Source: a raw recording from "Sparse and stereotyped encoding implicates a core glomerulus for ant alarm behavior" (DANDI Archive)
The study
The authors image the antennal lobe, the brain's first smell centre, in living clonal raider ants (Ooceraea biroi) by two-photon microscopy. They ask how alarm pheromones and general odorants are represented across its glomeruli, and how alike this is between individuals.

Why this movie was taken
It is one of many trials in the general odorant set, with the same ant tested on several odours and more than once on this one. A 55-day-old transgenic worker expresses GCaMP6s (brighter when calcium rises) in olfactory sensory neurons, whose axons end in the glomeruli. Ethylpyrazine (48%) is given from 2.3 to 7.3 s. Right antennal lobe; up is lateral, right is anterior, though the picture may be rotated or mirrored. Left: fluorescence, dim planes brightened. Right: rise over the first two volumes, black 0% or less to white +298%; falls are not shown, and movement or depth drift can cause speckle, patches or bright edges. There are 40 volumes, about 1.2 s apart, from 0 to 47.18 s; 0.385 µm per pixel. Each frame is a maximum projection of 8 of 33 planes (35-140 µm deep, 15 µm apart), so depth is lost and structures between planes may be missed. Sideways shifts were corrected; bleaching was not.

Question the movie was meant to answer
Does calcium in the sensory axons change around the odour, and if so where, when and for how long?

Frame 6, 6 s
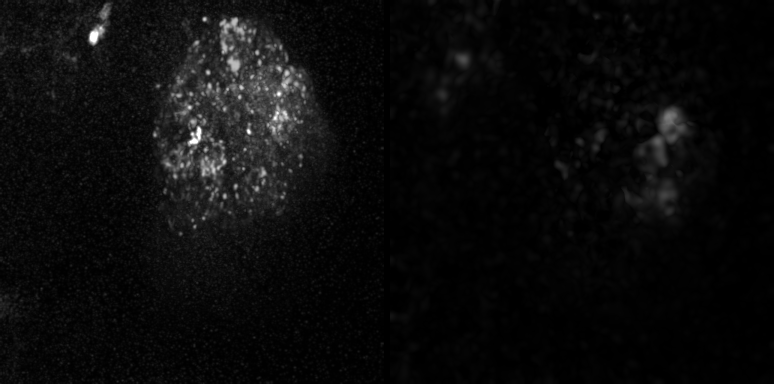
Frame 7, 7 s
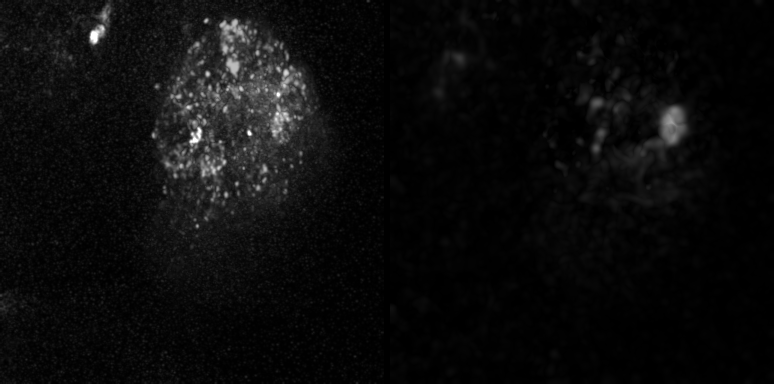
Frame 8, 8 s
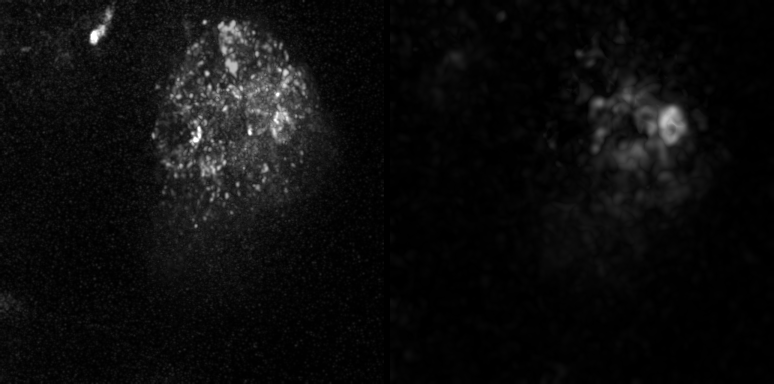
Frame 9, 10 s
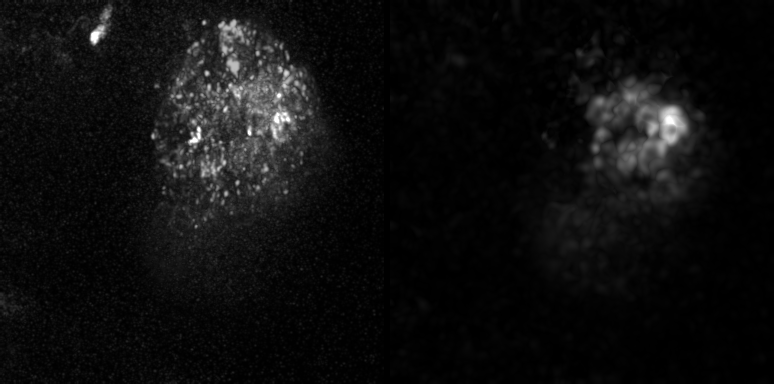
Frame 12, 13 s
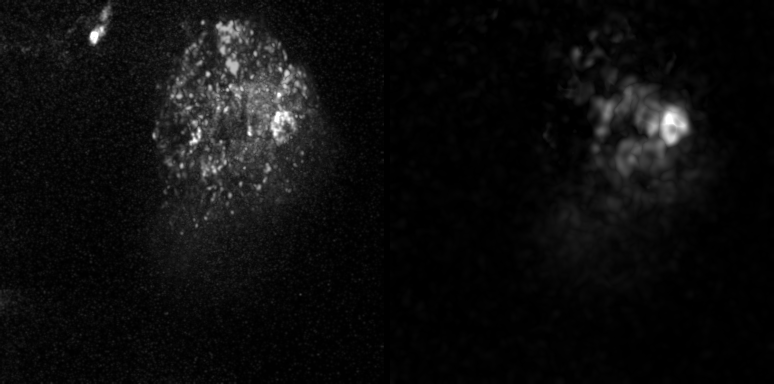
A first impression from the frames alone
One glomerulus-sized input stays high for almost 40 s after a 5 s ethylpyrazine pulse. Frames: this site rises at 5 s, is on a plateau from about 18 s, and has lost only about a tenth by 47 s, while nearby responsive units return almost to baseline. Resting-fluorescence brightening matches at the same place. Established: GCaMP6s normally decays over a second or a few seconds, so the sensor alone cannot explain the tail. Inference: selective prolonged receptor firing (odour retained at the antenna, slow odour-receptor unbinding) or locally slow calcium clearance. My notes say a second ethylpyrazine trial in this ant also stays high and 3-hexanone decays further, which favours an odour- or receptor-specific cause. Persistent after-responses are known in flies, so the class is not new, but a single ant glomerulus acting as a lasting trace of one odour would be worth following.

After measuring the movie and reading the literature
One ant smell input outlasts its odour pulse
In both ethylpyrazine trials examined from one ant, calcium in the sensory axons at one glomerulus-sized spot of the smell centre was still at about three quarters or more of its peak when recording stopped 40 seconds after a 5-second puff, and whether odour lingering at the antenna explains this is untested.

Ant glomeruli receive axons of sensory neurons thought to share a receptor, so a signal confined to one glomerulus-sized site suggests one input class. The tests that would separate causes (odour at the antenna, dose, blank, another odour at the same glomerulus) could not be run. The one proxy, 3-hexanone, failed as a test: signal at the registered place decays to 34%, but the ring pattern is absent (best correlation 0.15-0.33, against 0.90 in the ethylpyrazine repeat). The reader's odour- or receptor-specific cause is therefore unsupported, not refuted.

What is seen holds in 2 of 2 ethylpyrazine trials of one ant. In the main trial a site 11.7 um across starts at 4.8 s, during the pulse, reaches 90% of maximum at 18 s and keeps 84% of plateau at 47 s. It is the only one of 7 response maxima to keep 70% or more; other responding pixels fall from 106% to 9%. In the repeat the same place starts at 4.8 s and keeps 75% at the registered mask, but 2 of 10 maxima keep 70% and neighbours still hold almost half their peak. Selectivity is clear in one trial, weak in the other. Across ants it is 0 of 2 demonstrated.

Could processing have made it? The right panel takes the largest dF/F among 8 of 33 planes against only two baseline volumes, so planes can be mixed and a depth shift could mimic a rise. In the main trial this is unlikely: the fluorescence panel agrees, unclipped pixels share the tail, and local tissue correlation stays 0.87-0.97. In the repeat it drops to 0.76, so some contribution there is possible.

The most economical account is odour lingering after a 48% stimulus and holding a sensitive class near ceiling. Neighbours outlast the pulse too, with 15 s and 42 s decays, and the ring leads them by one volume in the main trial. Against it, the repeat shows no lead, and a fixed saturation curve fails because the ring is higher on the fall than on the rise at equal neighbour level. Slow unbinding or calcium clearance remain open.

The source paper could not be opened. The follow-up averages frames 9-14 for maps and gives full traces for six glomeruli that ethylpyrazine does not activate. Slow, class-specific sensory responses are known in flies (PMC5696509). What remains new is an ant example of at least 40 s, in one animal.

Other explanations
1. Slow odour-receptor unbinding or lasting transduction without free odour (about 20%). For: local, repeats in this ant; hysteresis fits. Against: neighbours' tails also lengthen in the repeat. Not separable here from residual odour.
2. Slow calcium clearance or presynaptic calcium handling in these axons (about 13%). For: the signal is calcium, not spikes. Against: nothing decisive; the 3-hexanone comparison does not test it, because the ring pattern is not found in that movie (best correlation 0.15-0.33, all at the edge of the search, against 0.90 in the repeat).
3. Sensor saturation alone (about 3%). Against: other glomeruli in this ant reach about 800% with 3-hexanone and decay. dF/F is not absolute calcium, so this is not conclusive.
4. Depth drift, clipping or projection (about 6%). Against: stable tissue and unclipped tail in the main trial, same pattern in a second trial. For: local correlation drops to 0.76 in the repeat.
5. Coincident spontaneous activity (about 3%). Against: onset at 4.8 s in 2 of 2 trials.

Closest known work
PMC5696509 (passages read; nearest): Drosophila sensory neurons show slow calcium responses to some odour and neuron-class pairs after 1 s pulses, generally not back to baseline within a 15 s recording, and odour measured by photoionisation did not explain all of it. Same: odour- and class-specific slow return. Left as new: an ant, axon terminals at one glomerulus-sized site, ethylpyrazine, at least 40 s, in one ant, without odour measured.
PMC5960692 (passages read): 'prolonged' calcium responses in fly receptor-neuron axons after 10 s odour; same compartment, other species and odours; post-odour patterns in those axons were not predictive of chemical identity.
PMC4994068 (passages read): strong odour sustains fly receptor-neuron firing; lingering odour against intracellular cascades left unresolved, as here.
PMC11265976 (passages read): same ant and method; slower decline for 3-hexanone in PGb with age; other odour, glomerulus not stated to be the same.
PMC13066794 (abstract opening only): post-odour activity in locust antennal lobe and mouse olfactory bulb.
Super-sustained fly and ultra-prolonged mosquito CO2-neuron responses were recalled and searched for but the papers were not found, so not tested.

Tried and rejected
Clipping: clipped pixels removed, tail unchanged. Drift and focus: the same correlation measure flags ant C (down to 0.61) and ant B (0.79), so it can detect instability; main is stable, the repeat less so locally. Duplicated frames: none. Static saturation linking ring to neighbours: fails by hysteresis.
3-hexanone as a control for the same glomerulus: rejected. The decay at the registered mask is robust to 10 px shifts (ratio 0.30-0.36), but the ring pattern is absent and local tissue correlation falls to 0.56, much of it expected from the broad response.
Matching the glomerulus in ant C by pattern: rejected. An unconstrained search gives 0.85-0.87 at two different places at different times, so any compact bright spot fits. Its upper site climbs to the end with a dip near 31 s; a second ring declines to about 58%. Ant B: many spots across the lobe brighten and stay up, as do patches outside it.
Isopropanol: another ant, weak speckle. PMC13733831: only a short text, no match for the terms.

